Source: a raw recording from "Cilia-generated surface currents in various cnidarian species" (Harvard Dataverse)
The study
The authors filmed live cnidarians of many groups (corals, anemones, octocorals, hydrozoans, jellyfish groups and others) after applying a concentrated suspension of fluorescent beads, to trace any water movement along the body surface. There are usually three specimens per species, with no recorded treatments or controls.

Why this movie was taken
It is one of the species survey recordings, showing live Stomolophus meleagris (a scyphozoan), specimen #3. The stage is not recorded; other videos of the species are thought to show the small polyp. It is a single magnified colour-camera view under red fluorescence lighting. Beads (63-75 µm, inferred from the same-named video) are bright dots, clumps or defocused discs; cilia are not labelled, and tissue tints depend on the lighting. Orientation and time of bead application are unknown. The round black border is the edge of the optics. Beads can also move by sinking, leftover flow or the animal's own movements, and can stick in mucus; camera shifts and refocusing are possible. About 5.9 µm/pixel (inferred); 333 consecutive frames, 0.0667 s apart (rate unverified), covering 0-22.1 s of a 28 s sequence.

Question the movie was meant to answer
Do beads move along the animal's surface, and if so where, in which direction and how steadily?

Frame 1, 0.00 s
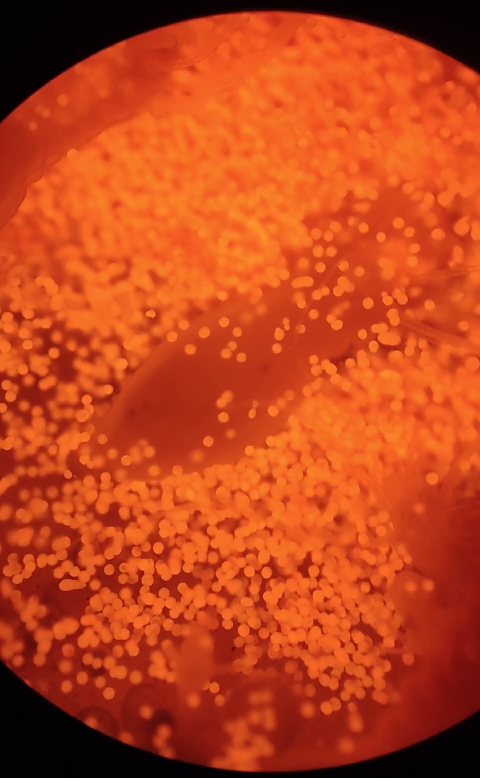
Stomolophus meleagris, the cannonball jellyfish, is built from two epithelia, an outer epidermis and an inner gastrodermis, separated by jelly-like mesoglea. In scyphozoans generally, many epithelial cells carry cilia whose coordinated beating can drive water and mucus along the surface, helping to move food, clear debris and renew the water next to the tissue. Muscle contraction moves water too, and in the swimming medusa it is the main pump. The beads, about 63-75 µm across and far larger than any cilium, test whether the surface can carry a load: ciliary transport should move them in a consistent direction along the tissue, whereas contraction should shift beads and tissue together, and sinking or leftover flow should ignore the tissue's contours.

At the start, the animal is already heavily loaded. A smooth, elongated tissue lobe, well over a millimetre long, lies mostly bare between dense banks of beads, with only scattered beads on its face. The lobe may have shed or transported its beads, but they may equally have settled into the hollows beside it, or mucus may be holding the banks together. Further tissue borders the banks. Whether this is a polyp or part of a medusa is unclear, and one frame cannot show whether anything is moving.

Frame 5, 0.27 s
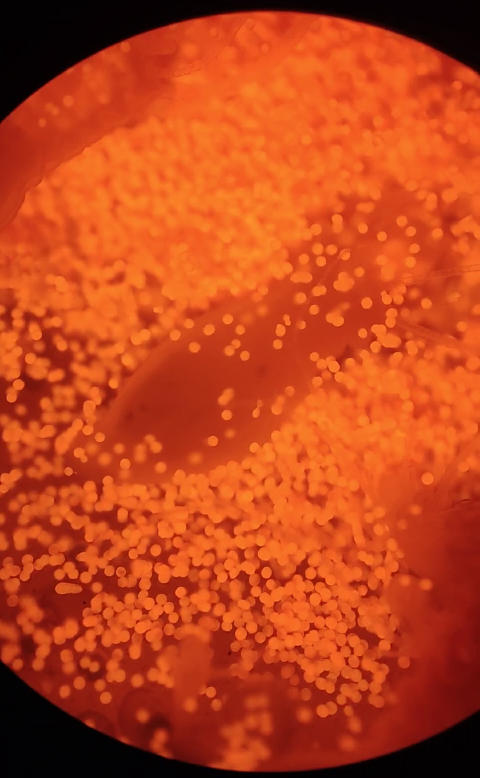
Beads on the exposed lobe are already moving across the tissue. Those on its face drift along the long axis, away from the rounded tip, and beads beside the tip's upper flank go the same general way. Apart from brief jolts of the whole field, the lobe beads cover roughly 50 µm against fixed objects in the dish, about one bead width, which is near 0.2 mm/s if the rate is right. The lobe's own dark specks hardly follow them, so neither shake nor whole-lobe contraction explains the difference.

The bank below the lobe is not at rest either. Beads along its upper edge travel almost as far as those on the lobe, about 45 µm, and many beads deeper in it advance 10-20 µm the same way, while the densest part hardly moves. Much of the bank is therefore still suspended or rolling in moving water, rather than packed down or bound in mucus. Movement along the lobe fits cilia pushing the water or mucus next to the epidermis, but a current left over from adding the beads would carry lobe and bank beads alike, as seen here.

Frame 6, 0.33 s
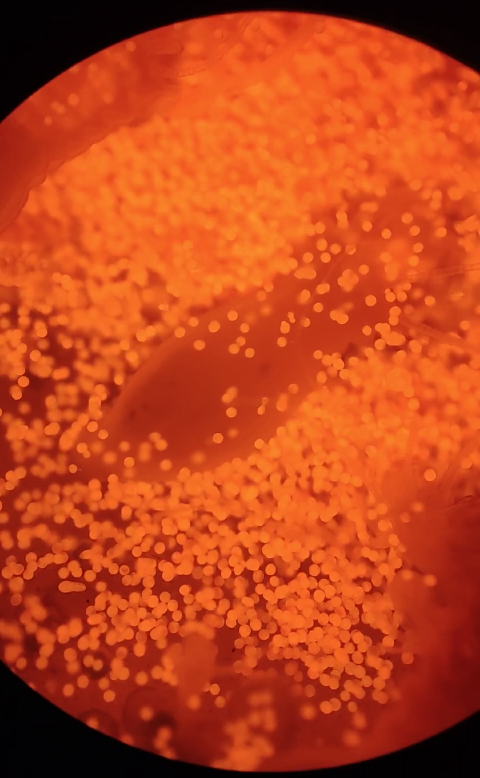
No distinct surface transport shows over this interval. Beads on the lobe, beads in the bank below it and even a dark speck lying among the banked beads all shift together toward the lobe's far end, by about 25-35 µm. Neighbouring beads largely keep their spacing, whether on bare epidermis or packed in the bank. Cilia working only on the lobe could not carry all of these at once, so the specimen or its dish probably moved under the optics, whose rim stays in place. A body contraction that carried the surrounding material along is less likely but possible, because no clear bending or shortening of the lobe is visible.

Some lobe beads may gain a few micrometres on the bank, but that is about as small as the measurement error. The earlier drift along the lobe is therefore neither confirmed nor ruled out, and since this shift runs the same way, that drift must be judged only against neighbouring tissue.

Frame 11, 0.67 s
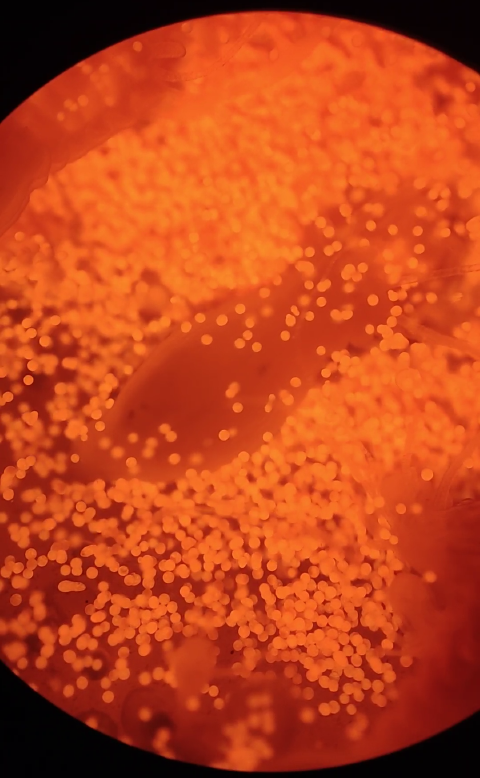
Beads over the lobe are being carried steadily along the epidermis, away from the rounded tip. Most of those that can be followed gain about 45-85 µm on the lobe's own dark speck and on fixed objects in the dish, roughly 0.15-0.25 mm/s if the frame rate is right. The gain builds gradually through the interval rather than in one jerk, so it supports the drift first seen at 0.27 s. The shared shift at 0.33 s largely reverses at once, pointing to a shake of the dish or camera rather than a body contraction.

Cilia driving a thin layer of water or mucus would fit this steady movement. However, the bank's beads nearest the lobe keep pace, at about 50 µm, those in the neighbouring banks cover 30-55 µm, and some beads just outside the tip drift the same way. A broader current passing over everything therefore remains possible. Movement shrinks with distance below the lobe and is nearly absent in the densest part of the lower bank, as expected where beads have already settled. The lobe itself shows no clear bending or shortening.

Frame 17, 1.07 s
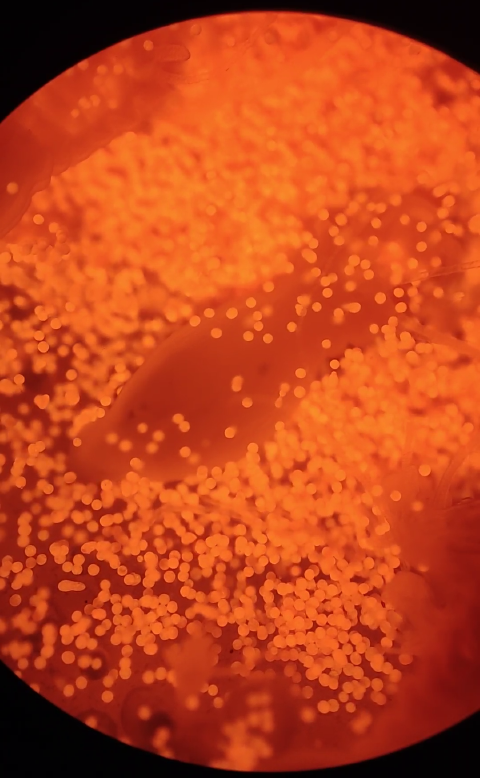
The flow carrying beads along the lobe continues steadily, and it now looks far wider than a thin layer at the lobe's surface. Most trackable beads on the lobe's face move 55-100 µm away from the rounded tip, roughly 0.15-0.25 mm/s, while the lobe's outline barely shifts. The beads gain ground in nearly every frame, as expected of water or mucus in continuous motion rather than one muscular twitch.

Some loose beads and a small clump well outside the tip travel at similar speed, angled more toward the upper bank. The banks themselves are also streaming: beads along the top of the lower bank and in the upper bank cover about 40 µm, and those below the lobe's far end about 65 µm. This weakens the idea of transport by the lobe's epidermis alone. Cilia on several surfaces could together entrain this water, but pumping elsewhere in the animal or leftover flow from adding the beads remains possible. Only the densest, lowest beads stay still, probably because they have settled.

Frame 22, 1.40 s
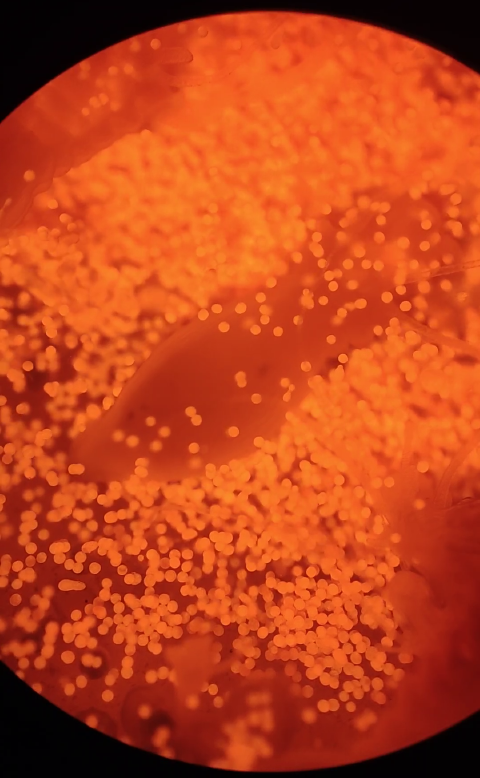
The broad flow persists at about the same pace, and the animal's tissue still shows no contraction that could account for it. Most beads over the lobe advance about 45-95 µm away from the tip, roughly 0.15-0.3 mm/s, while the lobe's outline and the oblong body in the lower bank stay nearly fixed.

Loose beads and a clump outside the tip cover about 95-100 µm, again angled toward the upper bank, and one bead beside the upper tissue goes about 120 µm. Water away from the lobe therefore moves at least as fast as water over it, which argues further against the lobe's epidermis as the only driver.

Over the lobe, a bead pair and a nearby single bead gain only about 25-30 µm while neighbours move two to three times as far. The slow ones may be dragging on mucus or lying in a different layer of the flow; without bead depths, that difference cannot separate ciliary driving from a passing current.

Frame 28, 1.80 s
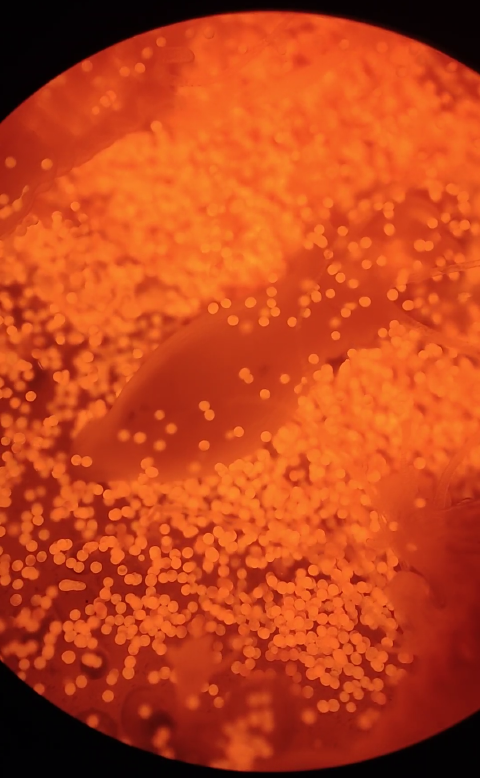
Flow over the animal continues away from the rounded tip, while the lobe's dark specks and the oblong body in the lower bank stay put, so the tissue still shows no contraction moving the beads. Speed varies sharply over short stretches of epidermis: a bead pair on the lobe's face advances about 95-100 µm with its spacing nearly unchanged, whereas several beads between it and the tip gain only 30-55 µm. Some of the slower beads look softer in focus, so they probably lie at another depth. If they are nearer the tissue, drag at the surface under a passing current would explain the lag; if farther away, ciliary driving would fit better.

At the tip's lower margin, two touching beads ride about 60-70 µm up over the tip and their gap widens. The current is therefore carrying beads onto the lobe as well as along it, and these two are not firmly glued together by mucus.

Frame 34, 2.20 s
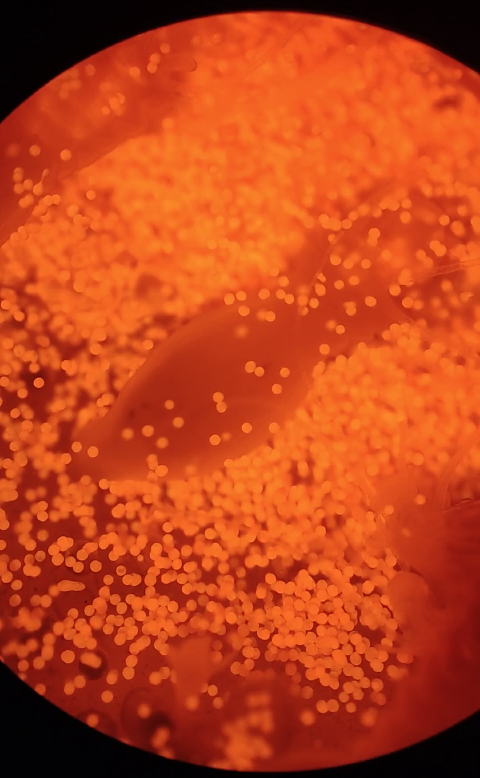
The current continues away from the rounded tip, and water layers at different heights above the animal now appear to move at different speeds and, in one place, in opposite directions. Two beads that overlapped on the lobe's face, and so must have been at different depths, pull apart as one goes roughly 85-100 µm and the other about 60 µm. Near the upper flank a much more blurred bead slips about 35 µm the other way, toward the tip. Such shear is expected beside any surface, but it identifies the driver only if the slower or reversed layer's depth is known.

The fastest flow seen lies beside the upper tissue, where two beads advance steadily by about 130-185 µm (0.35-0.45 mm/s). That again points to a driver beyond the lobe's epidermis, perhaps cilia or pumping elsewhere, or leftover flow. The two beads at the tip keep separating: the outer heads more toward the upper bank and the inner onto the lobe, so the flow fans out there. The lobe and the oblong body below stay nearly fixed, with no visible contraction of the lobe.

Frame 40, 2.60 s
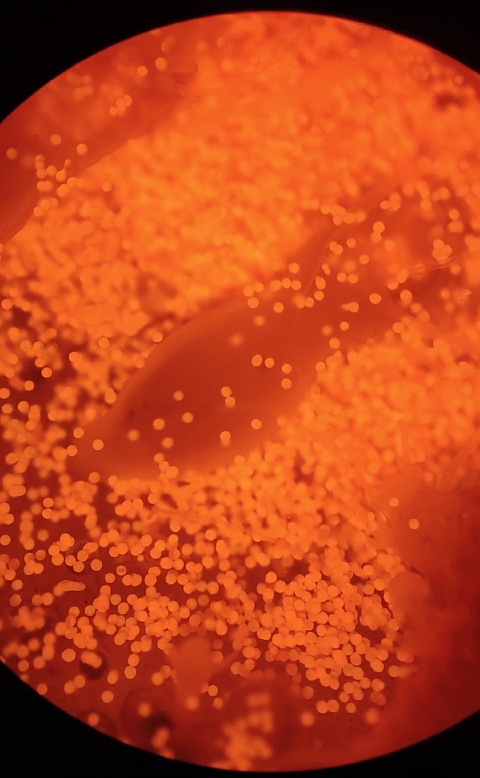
Water over the lobe is moving in opposite directions at different depths. Most beads on its face still travel away from the tip, by about 35-90 µm, but a blurred bead near the upper flank of the lobe moves about 60 µm back toward the tip. It gathers speed and then goes steadily backward, while the lobe's outline and the oblong body below stay fixed, so neither a shake nor a contraction of the lobe explains it. Its soft focus puts it in a different layer from the sharp beads, though whether above or below them is unclear.

The flow over the lobe is therefore not a single one-way current. One surface driving water forward could create such a return flow in a confined dish, but a leftover eddy could too; sinking alone would not carry the bead sideways.

Beside the upper tissue, beads still advance fastest, about 120-160 µm (0.3-0.4 mm/s), again suggesting that the lobe's own epidermis is not the only driver. Across the lower bank, the tissue at the field's edge gives a small twitch, about 18 µm over 2.3-2.5 s, without a matching movement of the lobe.

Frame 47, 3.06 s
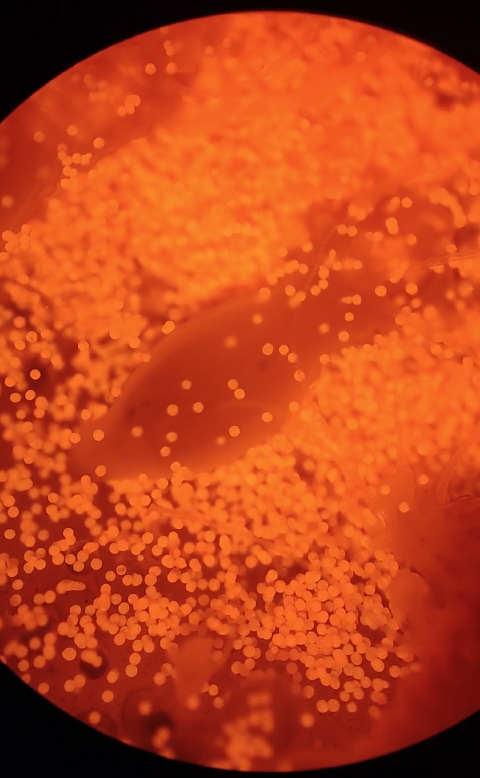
The current over the lobe continues, and opposing flow at different depths now shows at a second place. Near the middle of the lobe's lower half, a sharp bead overlapping a blurred one moves about 70-75 µm away from the tip, while the blurred bead slips about 30 µm back toward it. The first backward bead also continues, by another 40-50 µm. Two separate beads reversing makes a stray local swirl less likely, though a return flow or a larger eddy could explain both. The overlap alone does not show which bead lies nearer the epidermis, because the sharp disc would hide the faint one either way. The blurred layer could thus be a return flow above water driven forward at the surface, or a separate layer beneath an independent current.

Most other lobe beads advance about 40-130 µm while the lobe and the oblong body stay fixed. Beside the upper tissue, a loose cluster travels about 180 µm (near 0.4 mm/s), roughly keeping its arrangement, as shared flow or mucus would allow. Beads over tissue across the lower bank move about 100-130 µm toward that bank, so the flow differs between surfaces.

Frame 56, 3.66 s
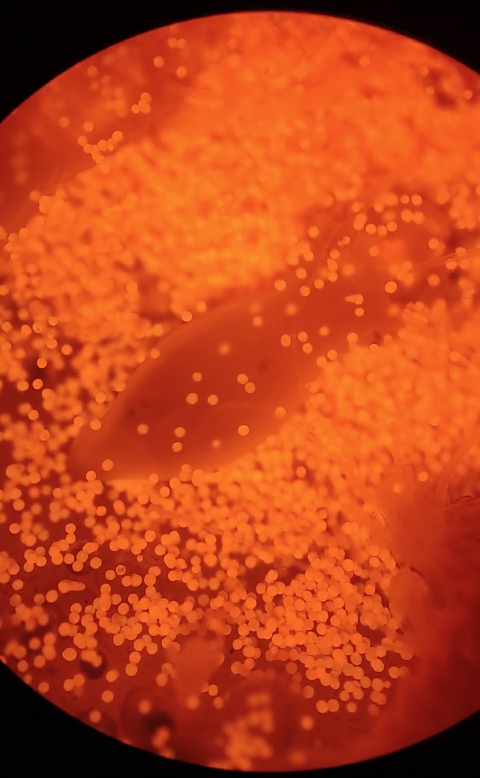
The layered flow over the lobe persists, with backward movement continuing beside the forward current. The blurred bead below the upper flank slips another 55-60 µm toward the tip and the one in the lower half about 35 µm, while most sharper beads advance 45-155 µm. Two other beads, one on the upper face and one farther along the lobe, scarcely move. That is expected if the flow passes through zero between opposing layers, though beads touching the epidermis or mucus would also stall. Because the lobe's specks and the oblong body stay fixed, contraction does not explain the pattern.

On the lobe, a trailing bead moves about 155 µm and closes on one moving 110 µm, so the water is sheared even among similarly sharp beads. Beside the upper tissue, the loose cluster travels roughly 190-250 µm (0.3-0.4 mm/s) and changes shape while staying together; soft mucus could link it, but common flow would suffice. The driver remains unresolved: ciliary flow with a return current and a leftover eddy both still fit.

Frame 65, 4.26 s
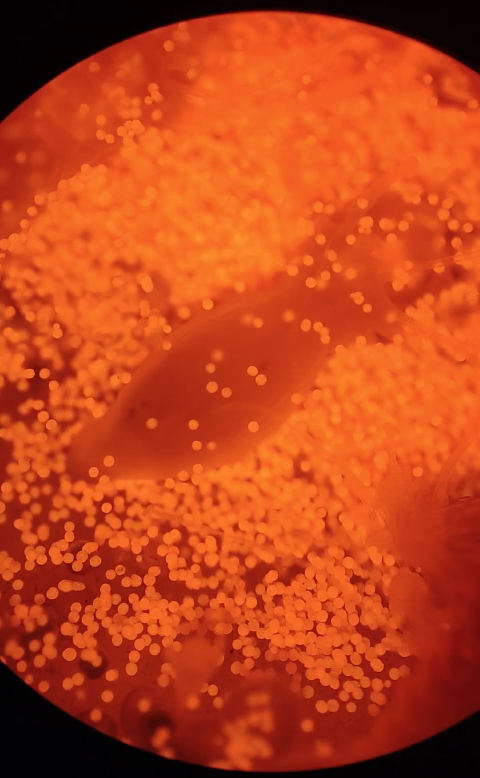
The animal's surroundings still carry two opposing flows, and neither has weakened after four seconds. Sharp beads over the lobe advance about 75-155 µm (0.12-0.26 mm/s), as fast as at the start. The blurred bead below the upper flank slips back about 60 µm and the one in the lower half about 35 µm. A third faint bead near the upper flank moves diagonally tipward by about 70 µm, so the backward layer probably extends along much of the lobe.

Each of the first two backward beads closes from about 265 to 100 µm on an oncoming sharp bead without deflecting it, as expected if they travel at different heights, unlinked by mucus. The epidermal specks stay fixed, so contraction is not responsible.

Water stirred only at the lobe's millimetre scale should slow within seconds. This persistence therefore slightly favours continuous driving, perhaps ciliary, although a larger dish-wide eddy could last much longer. The two beads at the tip gain only about 30 µm, suggesting slower water or surface drag there.

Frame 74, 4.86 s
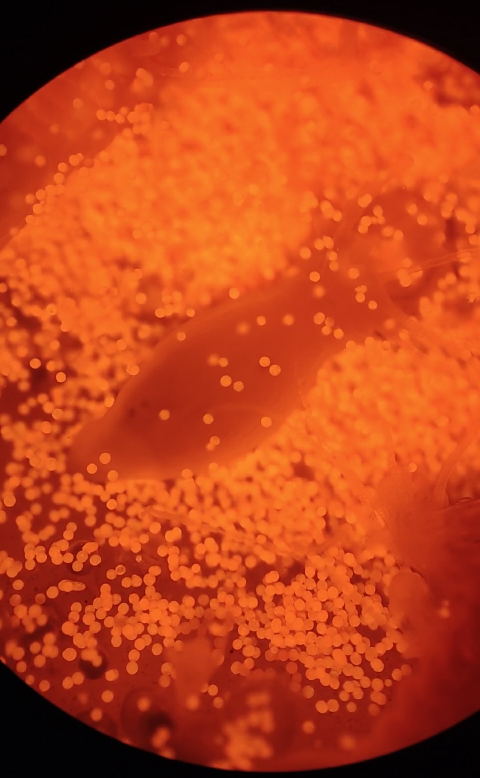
The neighbouring animal now twitches while two opposing water layers slide past each other above the lobe. At about 4.4-4.5 s the upper tissue jerks by roughly 45-50 µm within a single frame, away from the upper bank, too abruptly for the surrounding flow and so probably by muscle. It drags the nearest bank beads along by about 10 µm, whereas beads over the lobe show no matching surge. Along that tissue's margin beads stream in file at about 0.35-0.45 mm/s.

On the lobe, both expected bead encounters have happened. Below the upper flank, a sharp bead advances about 90 µm while the blurred bead slips about 40 µm toward the tip. In the lower half, a sharp bead advances about 95 µm across a faint one that moves back only 10-20 µm. Each pair overlaps or nearly does without obvious deflection, so they travel at different heights, unlinked by mucus.

Both backward beads have slowed, but most sharp beads still cover 80-95 µm (about 0.15 mm/s), so the forward flow is not fading with them. The slowed beads may have drifted or sunk toward the layer where flow reverses.

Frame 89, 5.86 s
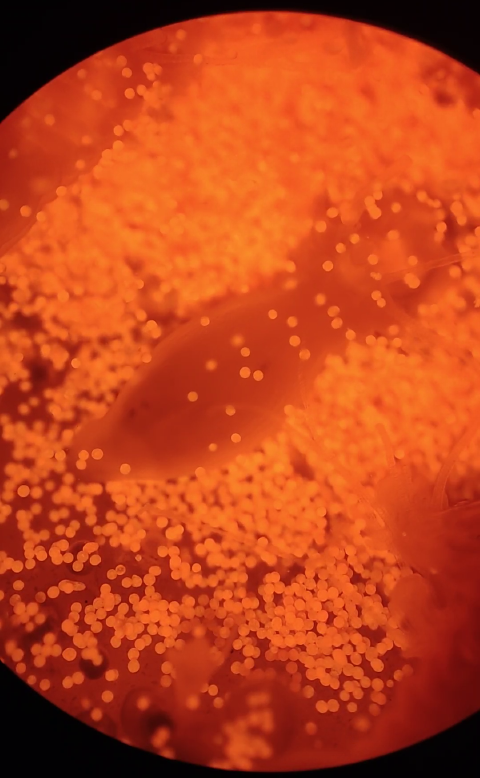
Forward flow along the lobe continues undiminished, although the beads around the animal are now coming to rest. Beyond the tip and in the neighbouring banks, beads that streamed at about 0.1 mm/s two seconds ago have mostly slowed to a near stop, probably as they reach the bottom. Sharp beads over the lobe still advance about 125-215 µm in a second. Movement therefore outlasts the settling wherever beads remain suspended above tissue.

The opposing flow weakens at the beads that first revealed it. The blurred bead below the upper flank slips back only about 35 µm and the one in the lower half stalls. The first has also begun to sharpen, so both have probably drifted or sunk toward the level where flow reverses. The layer itself has not stopped: the third blurred bead moves about 80-90 µm, diagonally across the lobe and slightly tipward.

The flow now divides at the tip. The two beads followed there move mainly sideways across it toward the upper flank, by about 50 and 90 µm, while a neighbour just below travels about 85-100 µm along the lobe. Water meeting a blunt obstacle would part in this way. The lobe's specks stay fixed, so contraction does not explain the split.

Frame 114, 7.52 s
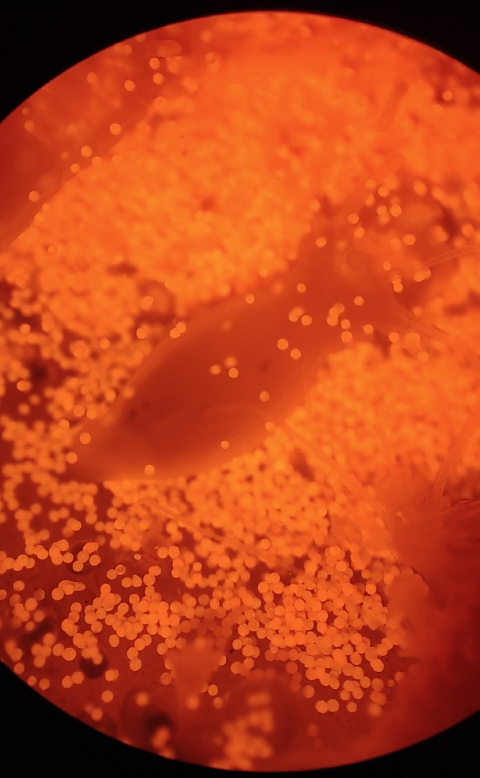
The current visibly parts around the lobe's tip and runs along both flanks. The outer of the two followed beads rounds the upper side of the tip, speeds up and turns forward along the flank, about 300 µm in all; the inner follows it by about 140 µm. A bead on the lower side instead advances about 150-160 µm along that margin. Such splitting is expected where a wide current meets a blunt obstacle, although cilia on the flanks could also draw water past it.

Sharp beads on the lobe still cover 210-350 µm (about 0.13-0.2 mm/s), so the flow is not fading. The first backward bead has stopped gaining on the tip and begins to creep forward, becoming sharper as it does, and the lower one creeps forward about 75 µm. Both have probably changed depth, leaving the return layer. The third still moves diagonally tipward, about 130 µm, so the opposing layer persists. The epidermal specks stay fixed, without visible contraction of this animal, but the neighbouring tissue twitches again at about 7.3 s, by roughly 25 µm in one frame.

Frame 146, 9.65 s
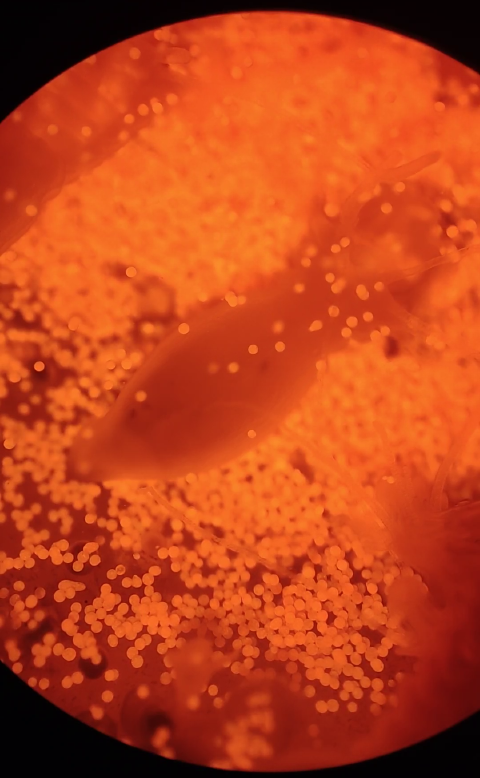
The animal now moves by itself for the first time. At the far end of the lobe, a slender, blunt-ended arm that lay nearly straight develops a bend, and its tip swings about 150-200 µm downward after 8.9 s. On the opposite side of that end, a gap opens among the banked beads beside another fine strand, probably because a second arm pulled or flexed. These arms look like tentacles, so the lobe is probably a polyp with its stalk at the tapered tip and its mouth at the other end. Longitudinal muscle could bend a tentacle this way, although passive deflection remains possible.

Flow along the body was already steady and does not change noticeably: sharp beads travel about 200-375 µm (0.1-0.18 mm/s) from the presumed stalk toward the tentacles, while the body's specks stay fixed. Tentacle bending therefore did not start this flow. The first and third blurred beads meet, stop moving tipward and turn forward, sharpening as they do, which links sharp focus with the forward layer. Meanwhile two fainter beads that came in over the upper flank cross diagonally tipward by about 230-265 µm, so the opposing layer is being resupplied from outside the body's outline.

